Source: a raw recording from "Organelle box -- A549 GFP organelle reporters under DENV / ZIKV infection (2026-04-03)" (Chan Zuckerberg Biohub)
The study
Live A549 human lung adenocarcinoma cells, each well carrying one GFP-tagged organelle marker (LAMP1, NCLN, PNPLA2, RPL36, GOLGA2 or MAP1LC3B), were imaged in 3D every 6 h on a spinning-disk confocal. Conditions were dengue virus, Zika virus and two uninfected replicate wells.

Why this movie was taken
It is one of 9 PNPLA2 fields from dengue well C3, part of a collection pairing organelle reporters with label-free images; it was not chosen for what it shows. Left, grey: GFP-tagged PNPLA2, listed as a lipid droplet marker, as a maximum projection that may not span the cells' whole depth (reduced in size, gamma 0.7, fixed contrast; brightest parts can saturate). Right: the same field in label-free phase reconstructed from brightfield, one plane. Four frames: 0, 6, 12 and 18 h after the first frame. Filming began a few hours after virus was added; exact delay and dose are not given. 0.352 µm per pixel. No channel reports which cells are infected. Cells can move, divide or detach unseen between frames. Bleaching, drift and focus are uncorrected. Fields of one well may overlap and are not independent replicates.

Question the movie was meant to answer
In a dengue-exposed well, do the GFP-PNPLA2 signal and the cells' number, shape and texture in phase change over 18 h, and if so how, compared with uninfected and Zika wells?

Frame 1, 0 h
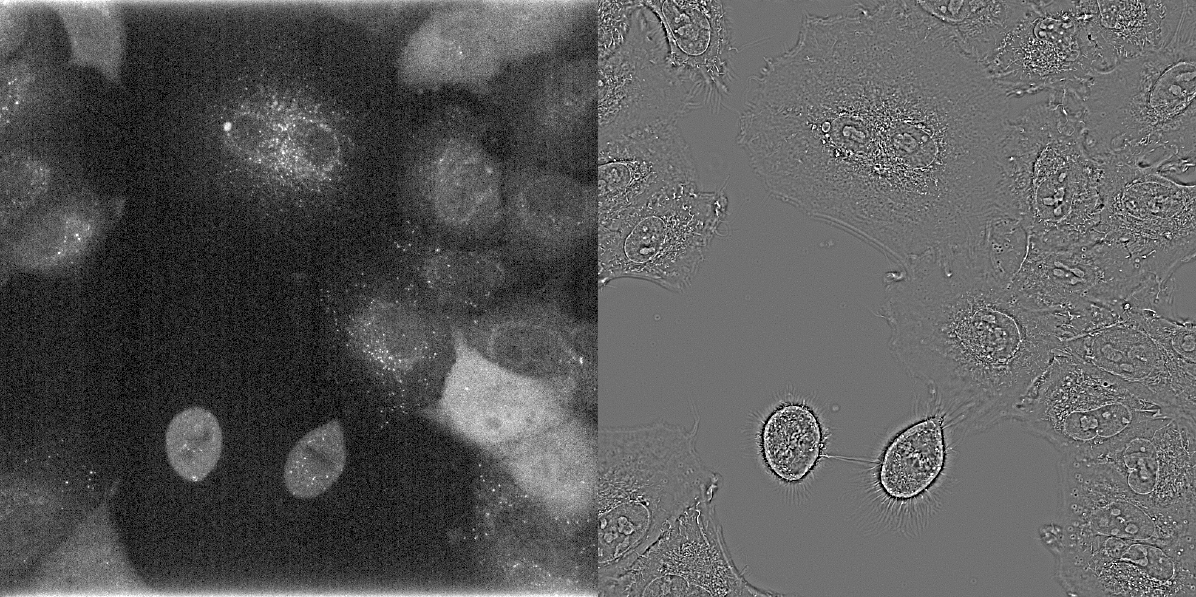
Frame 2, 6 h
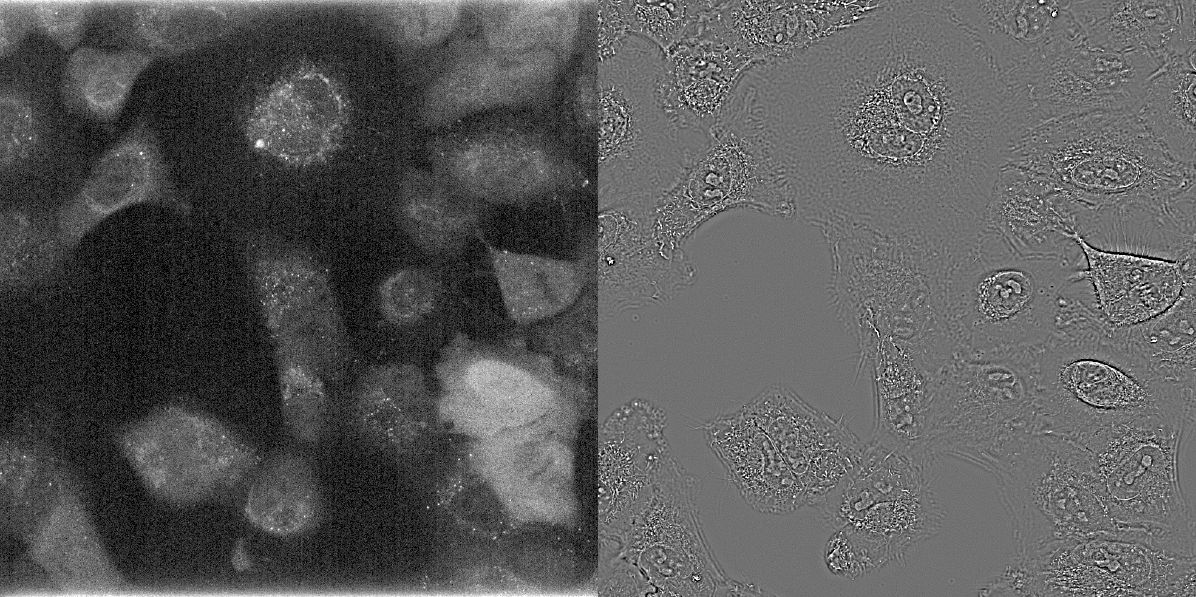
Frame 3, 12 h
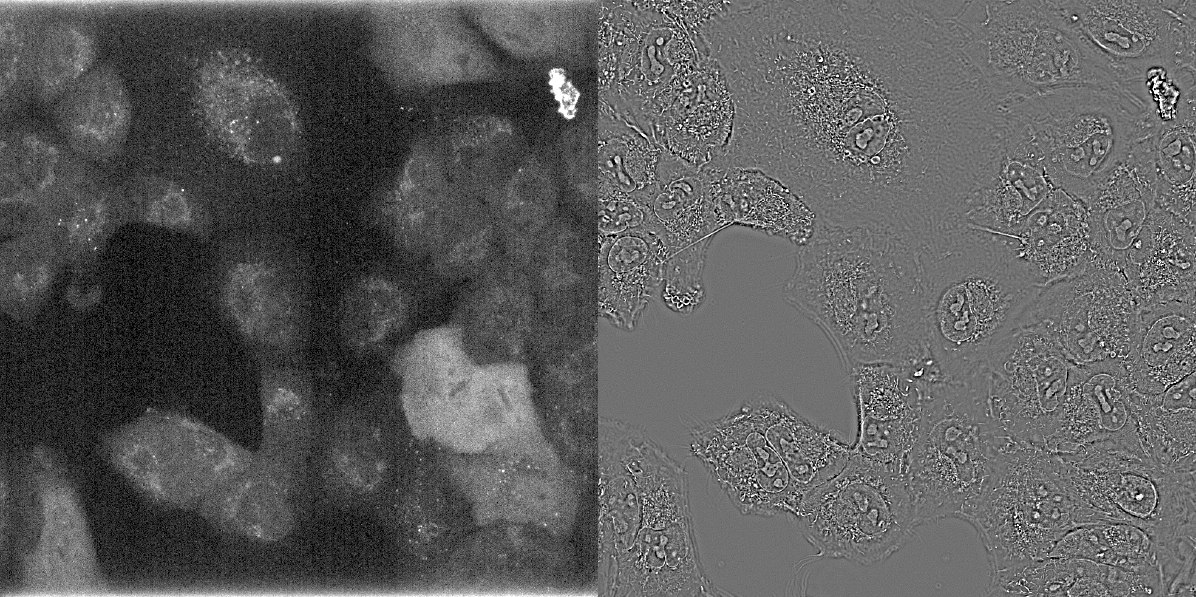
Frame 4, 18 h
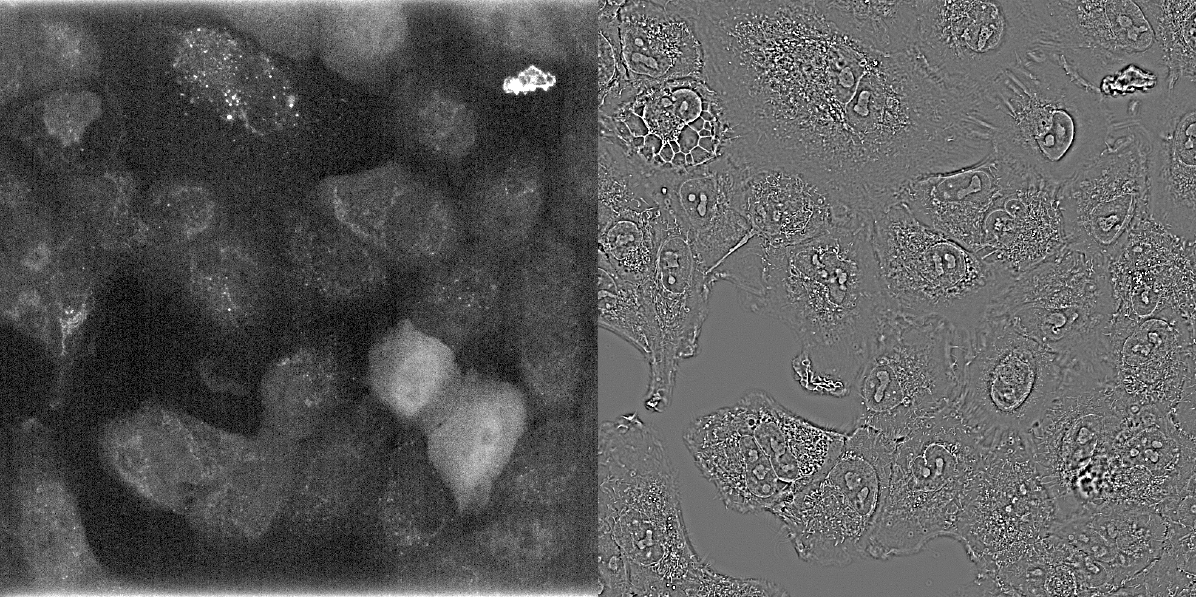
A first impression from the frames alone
One cell becomes a honeycomb of large clear vacuoles within 6 h while its nucleus stays defined. Phase at 18 h shows a cell packed with clear, sharply bounded compartments around an intact-looking nucleus, whereas only granular cells lay there at 12 h. PNPLA2 is confined to a compact area with no clear rims, which argues against giant PNPLA2-coated droplets. Endolysosomal swelling, macropinocytosis (methuosis-like), or ER dilation (paraptosis-like) are possible. The notes report no counterpart in three uninfected fields, but this is one unlabelled cell seen at one time.

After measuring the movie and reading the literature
One dengue-exposed cell fills with clear vacuoles
Between two pictures taken 6 hours apart, one lung cell in a dengue-treated well, seen only once in this state, came to be filled with many large clear bubbles around a still visible nucleus; whether the virus caused this is untested.

Tests missing or adverse, first. No channel shows infection, ER, lysosomes or fluid uptake, there is no later frame, and the z-stack is not available here. The one condition-level test I could run, a compartment detector scaled to each frame's texture, did not separate virus from uninfected fields.

What is seen: one cell, in 1 of 6 movies and at 1 of 4 time points, is packed with large clear compartments around a sharply outlined nucleus. Six hours earlier a granular cell with similar GFP lay there; identity across the gap is likely, not shown. Separable compartments are mostly 3-6 µm across. Walls are bright, lumens dark (173 and 77, medium 113). Lumen GFP (103) is near the adjacent thin lamella (90) and well below the cell body (230). The GFP-bright area fell from 639 to 307 µm² at similar mean brightness.

Could processing make this? Phase is one plane, not a projection or average, and neighbours in the frame are sharp and ordinary. The reconstruction exaggerates edges, so grey level is not refractive index. GFP is a maximum projection that may not span the cell, so the gap shows that little GFP-bearing cytoplasm lies within the projected depth only, and totals cannot be read from it.

The vacuoles are unlikely to be lipid: lumens are dark where nucleoli are bright, and no clear PNPLA2 rim appears. Wall GFP is slightly above lumen (118 v 103, correlation 0.14), as thin cytoplasm would give. ER, endolysosome and macropinosome remain open.

Repeats: the full honeycomb, 0 of 5 other movies. By unblinded eye, a DENV_2 cell has a small cluster of clear compartments and a ZIKV_7 cell one very large GFP-dark space; DENV_5 and two uninfected fields show none. With the scaled detector (k=5) the main movie gives 0, 0, 0, 7, and at 18 h the others give DENV_5 1, DENV_2 0, uninfected 1 and 0, Zika 4. At k=4 an uninfected field (5) exceeds both other dengue fields (3, 1), and at k=3 it exceeds the main movie (23 v 14). So the cell is exceptional, but a link to virus is not shown. I lowered the probability that virus caused it to about 50%, and ER origin to about 40%.

The record reports nothing of this. The kind is known: the nearest paper opened says dengue induces vacuoles presumably from the ER; Zika vacuolation is well described, and drug-treated A549 can vacuolate by methuosis. What remains new is one live before-and-after view in a dengue-exposed A549 cell. Blind counts across all 18 h fields and wells, with NCLN and LAMP1 localisation, would test cause and origin.

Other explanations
Cause rival: spontaneous or stress vacuolation unrelated to virus, about 45%. For: one cell, infection unlabelled, detector counts do not separate conditions. Against: no comparable cell seen in two uninfected fields, which is too few to exclude a rare event.

Organelle rival: endolysosomal or macropinocytic (methuosis-like) swelling, about 35%. For: clear empty lumens; A549 makes macropinosome-derived vacuoles under a drug. Against: no such drug here; nothing in these channels separates it from ER.

Extracellular gaps between folds of a retracting cell, or a compact cell in or over another vacuolated cell, about 12%. For: compact GFP body with a heavy phase edge, vacuoles mostly on one side, GFP area halved. Against: closed polygons inside a continuous margin; one nucleus seen. The z-stack would decide.

Giant lipid droplets, about 3%. Against: lumens dark where nucleoli are bright; no clear PNPLA2 rim. Wall GFP is slightly above lumen (118 v 103), which thin cytoplasm in the septa explains but does not prove.

Artefact of focus, reconstruction or projection, about 3%. Against: sharp ordinary neighbours; phase is a single plane, and an independent GFP channel has a matching gap.

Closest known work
Nearest paper opened: PMC5342458, a review stating that dengue and West Nile viruses induce vacuoles, presumably from the ER, citing dengue work in Vero and hepatoma cells. Same kind of change and same virus; differs in cell type. Left as new: only a live, label-free before-and-after view of one dengue-exposed A549 cell.
PMC6971992 (opened): review of Zika ER-derived vacuolation and paraptosis-like death. Same look; different virus.
PMC7508361 (opened): Zika-infected human myoblasts, strong vacuolation at 48 h; different virus and cell.
PMC8121593 (opened): dengue-exposed blood monocytes, 83% v 24% vacuolated at 24 h; same virus, phagocytes.
PMC1082913 (opened): huge vacuoles in dengue-exposed monocytes within hours by phagocytosis and macropinocytosis; same virus, different cell and timing.
PMC9267113 (opened): drug-induced methuosis in A549; same cell line, different cause.
PMC9431523 (opened): Zika cytopathic effect in A549; the passages returned do not mention vacuoles.
PMC5470047 (Monel et al. 2017; not available): the primary Zika paper, known here only through papers citing it.
PMC9555206 (abstract only): Zika vacuoles in neural progenitors.

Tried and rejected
Compartment detector as a condition-level count: at fixed threshold 18 it seemed to favour virus wells, but at threshold 10, and when scaled to each frame's texture, it does not. It responds to this cell, but also to debris and granular cells, and detects the milder DENV_2 cell weakly (1 compartment at k=4, 0 at k=5), so it cannot exclude mild cases elsewhere.
PNPLA2 on vacuole walls: wall 118 v lumen 103, correlation 0.14; too weak to claim.
Halved GFP area as protein loss or cytoplasm squeezing: a maximum projection cannot measure total content.
Dark-ball granular cells in un1_4 and DENV_5 as counterparts: small dark granules, not polygonal clear compartments, by eye.

